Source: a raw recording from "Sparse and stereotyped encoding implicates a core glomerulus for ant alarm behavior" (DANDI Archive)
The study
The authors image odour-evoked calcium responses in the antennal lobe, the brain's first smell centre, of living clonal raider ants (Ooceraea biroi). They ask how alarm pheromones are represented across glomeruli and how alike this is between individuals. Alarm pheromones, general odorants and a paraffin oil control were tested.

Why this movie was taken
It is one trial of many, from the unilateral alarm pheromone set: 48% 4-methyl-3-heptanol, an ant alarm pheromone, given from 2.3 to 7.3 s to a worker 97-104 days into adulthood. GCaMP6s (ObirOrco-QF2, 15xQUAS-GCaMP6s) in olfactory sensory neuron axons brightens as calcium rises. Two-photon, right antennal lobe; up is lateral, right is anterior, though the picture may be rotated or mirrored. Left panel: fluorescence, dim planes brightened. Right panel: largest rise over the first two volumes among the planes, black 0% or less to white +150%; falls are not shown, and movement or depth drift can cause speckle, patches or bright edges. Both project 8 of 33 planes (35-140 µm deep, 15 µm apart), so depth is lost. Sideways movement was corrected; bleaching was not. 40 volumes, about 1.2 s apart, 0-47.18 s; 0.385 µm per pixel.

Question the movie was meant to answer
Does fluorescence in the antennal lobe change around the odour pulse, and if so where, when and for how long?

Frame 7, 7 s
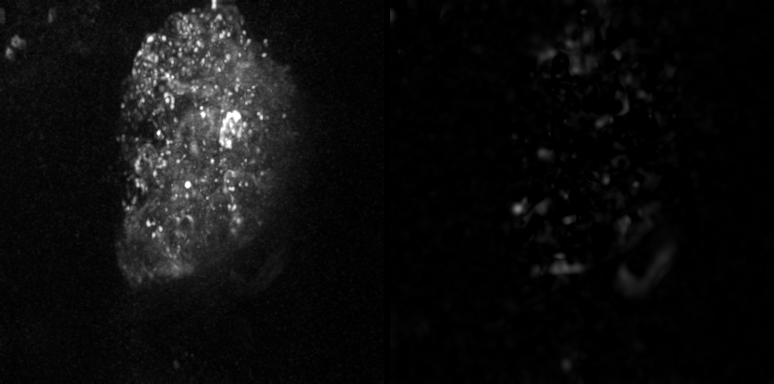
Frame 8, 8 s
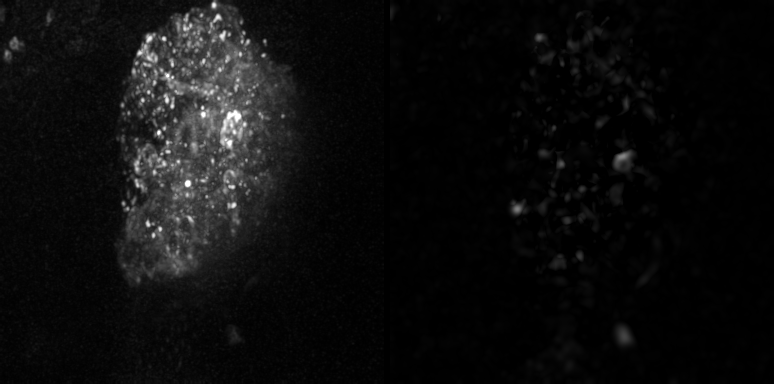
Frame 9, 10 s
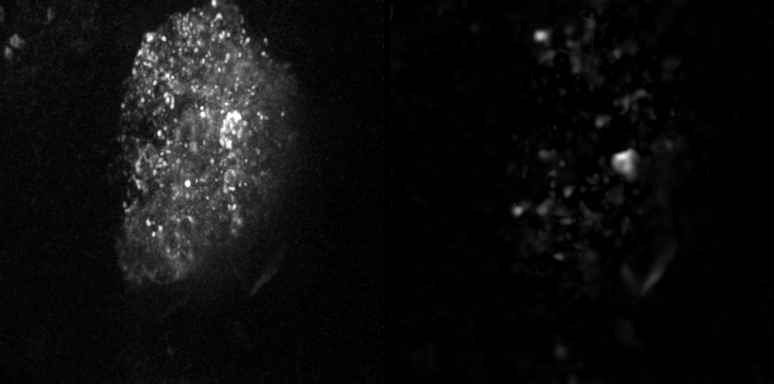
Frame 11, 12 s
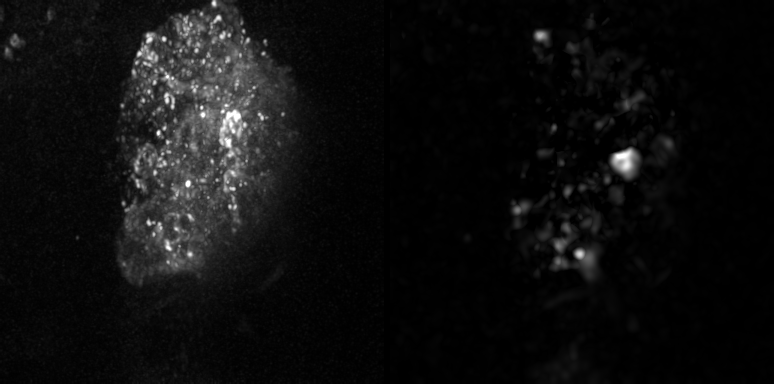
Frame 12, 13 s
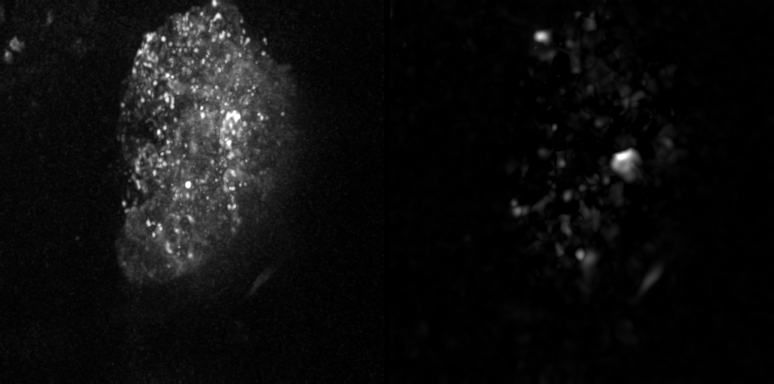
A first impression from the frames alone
One glomerulus ramps for about ten seconds after the pheromone pulse ends and takes about thirty seconds to recover. Seen: a rounded patch fixed in place is faint at 7 s and distinct at 8 s. It strengthens to about 17 s, stays strong past 25 s, is grey by 38 s and is nearly gone by 47 s. Established: GCaMP6s usually rises and decays over a second or a few seconds, and many insect sensory neurons adapt during steady odour. Inference: calcium entry probably continues long after the valve closes, with little adaptation. Lingering odour near the antenna, slow odorant clearance in the sensilla, persistent firing, or slow calcium extrusion could cause this. Because an alarm state should outlast a brief puff, a persistent peripheral signal would be functionally interesting. Slow delivery is the dull and quite plausible alternative.

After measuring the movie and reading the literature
Alarm odour response arrives late and fades slowly
In two of two recordings from one living ant, a small spot in the brain's smell centre brightens only after a five-second puff of alarm odour should have ended and then fades over tens of seconds, but the odour itself may have arrived late and lingered, so this does not show a lasting alarm signal.

What cannot be tested comes first: these data have no odour measurement at the antenna and no available paraffin oil trial, and the isopropanol trial fails as a clean negative. Its approximately aligned site rises late, to 34-76%, in a drifting movie. So neither the cause of persistence nor specificity for the pheromone is shown.

What is seen is a response of one glomerulus-sized patch to 4-methyl-3-heptanol. It averages 112% above baseline, while 0 of 213 other non-overlapping sites reach half of that, and it more than doubles relative to its surroundings in raw fluorescence. In 2 of 2 trials of this odour in this ant, the first clear rise is in the same frame, at 8.5 s. That is one animal.

The first reader's timing needs amendment. There is no reliable rise at 7 s. Three quarters of the peak is reached in the second responding volume. A slower climb to 17-20 s then follows in the main trial, but image change is so tightly tied to time that its origin is undecided, and the repeat peaks earlier, at 13-14.5 s. The response falls below half at 35 s here and 25 s in the repeat. At 38.7 s the repeat is at 2%, in a reasonably matched frame, against 44% here. 'Thirty seconds to recover' is thus one trial's value. Bleaching and depth change also distort recovery: relative to its surround the patch is still 32% up at 47 s.

The late onset, 6.2 s after nominal valve opening, points to delivery lag. The laboratory's sister paper, with a 3 s valve delay, takes frames 1-5 as baseline and 9-14 as peak. Valve closure is therefore a poor marker of odour removal. In moths, sustained pheromone responses were attributed largely to odour in tubing, though some sustained activity remained. Drosophila sensory axons can show prolonged calcium after sharp pulses.

Evidence against a purely common delivery curve is that patches decay unequally within one trial, 22 versus 35 s here and 27 to 39 s in another ant, whose onsets also range from 7.3 to 10.9 s. Receptor sensitivity, drift or neuronal persistence could each produce this.

Maximum projection over eight planes may alter size and duration, but is unlikely to create the sudden repeated rise. The source paper could not be opened; a sister-paper caption suggests that such time courses are plotted. I rate this an ordinary odour response, with slow delivery and offset likelier than a lasting neuronal signal.

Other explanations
1) Persistent sensory-neuron activity or slow calcium clearance in this glomerulus, about 0.25 as main cause of the tail. For: unequal decays in one trial; Drosophila ORN axons can show prolonged GCaMP signals after near-rectangular, PID-checked pulses. Against: nothing separates it from lingering odour; the repeat recovered sooner, including in frames with image similarity 0.74-0.79 (2% at 38.7 s, 0% at 47.2 s), so the duration is not fixed. Trial order is unknown. 2) Depth drift. About 0.03 for the patch itself; undecided for the climb after 10 s. For: bright neighbour falls to about 0.7, similarity falls to 0.81-0.83, patch brightness correlates with loss of similarity (r -0.58, frames 9-18). Against: 0 of 213 sites match it; sudden at the same frame in two trials; patch returns towards baseline while similarity does not; and in the repeat it is 97% in a frame with similarity 0.83. 3) Not pheromone-specific (air, mechanical or general-odour response), about 0.1. For: the approximately aligned isopropanol site rises to 34-76% late, including 53% in a frame with similarity 0.82. Against: that rise comes about 7-8 s later, in a drifting movie, with weak alignment; the olfactometer redirects rather than adds air. No paraffin trial to exclude it. 4) Coincident spontaneous activity, about 0.02; same frame in the repeat argues against.

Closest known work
Nearest: PMC11265976 (opened): same species, indicator, dose and rig style; caption indicates plotted glomerular time courses to alarm pheromones; in passages read it does not discuss a persistent alarm signal. Left as new: only the description of unequal decay among patches in these trials. PMC11449909 (opened in part): moth ORNs; sustained pheromone responses attributed to odour-delivery tubing, with a residual sustained activity that could last over 15 min; spikes, other insect. PMC5960692 (opened in part): Drosophila ORN-axon calcium classed on, off or prolonged, with sharp 10 s pulses; other insect, lower doses. PMC9941220 (not opened; abstract opening): this ant's alarm pheromone and behaviour. PMC2841603 (not opened): antennal-lobe calcium imaging in Camponotus fellah.

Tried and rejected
My first reading, that movement explains the slow climb, was rejected on retest: drift-adjusted slope is indeterminate. Whole-image alignment was weak (r 0.59 repeat, 0.45 isopropanol); local alignment on the bright cluster gave 0.89 and 0.65. An isopropanol patch at (206,226) rising at 15.7 s was not accepted as an odour response, but the late rise at the aligned site is reported as unresolved. Ant B and the low-dose hexanol ant show lobe-wide steps tracking image similarity, so latencies were not used. Ant C patches correlate positively with similarity during decay (r 0.34-0.61), so some of their decay could be drift. Plateau and decay fits (17 and 13.9 s main; 12 and 8.1 s repeat) only describe the curves. Projection: the maximum over 8 planes with falls hidden and baseline of two volumes could exaggerate amplitude, merge planes, or lengthen a response by handing over between planes; single planes are not available. It is unlikely to create the rise, seen in the differently processed left panel and in the repeat.

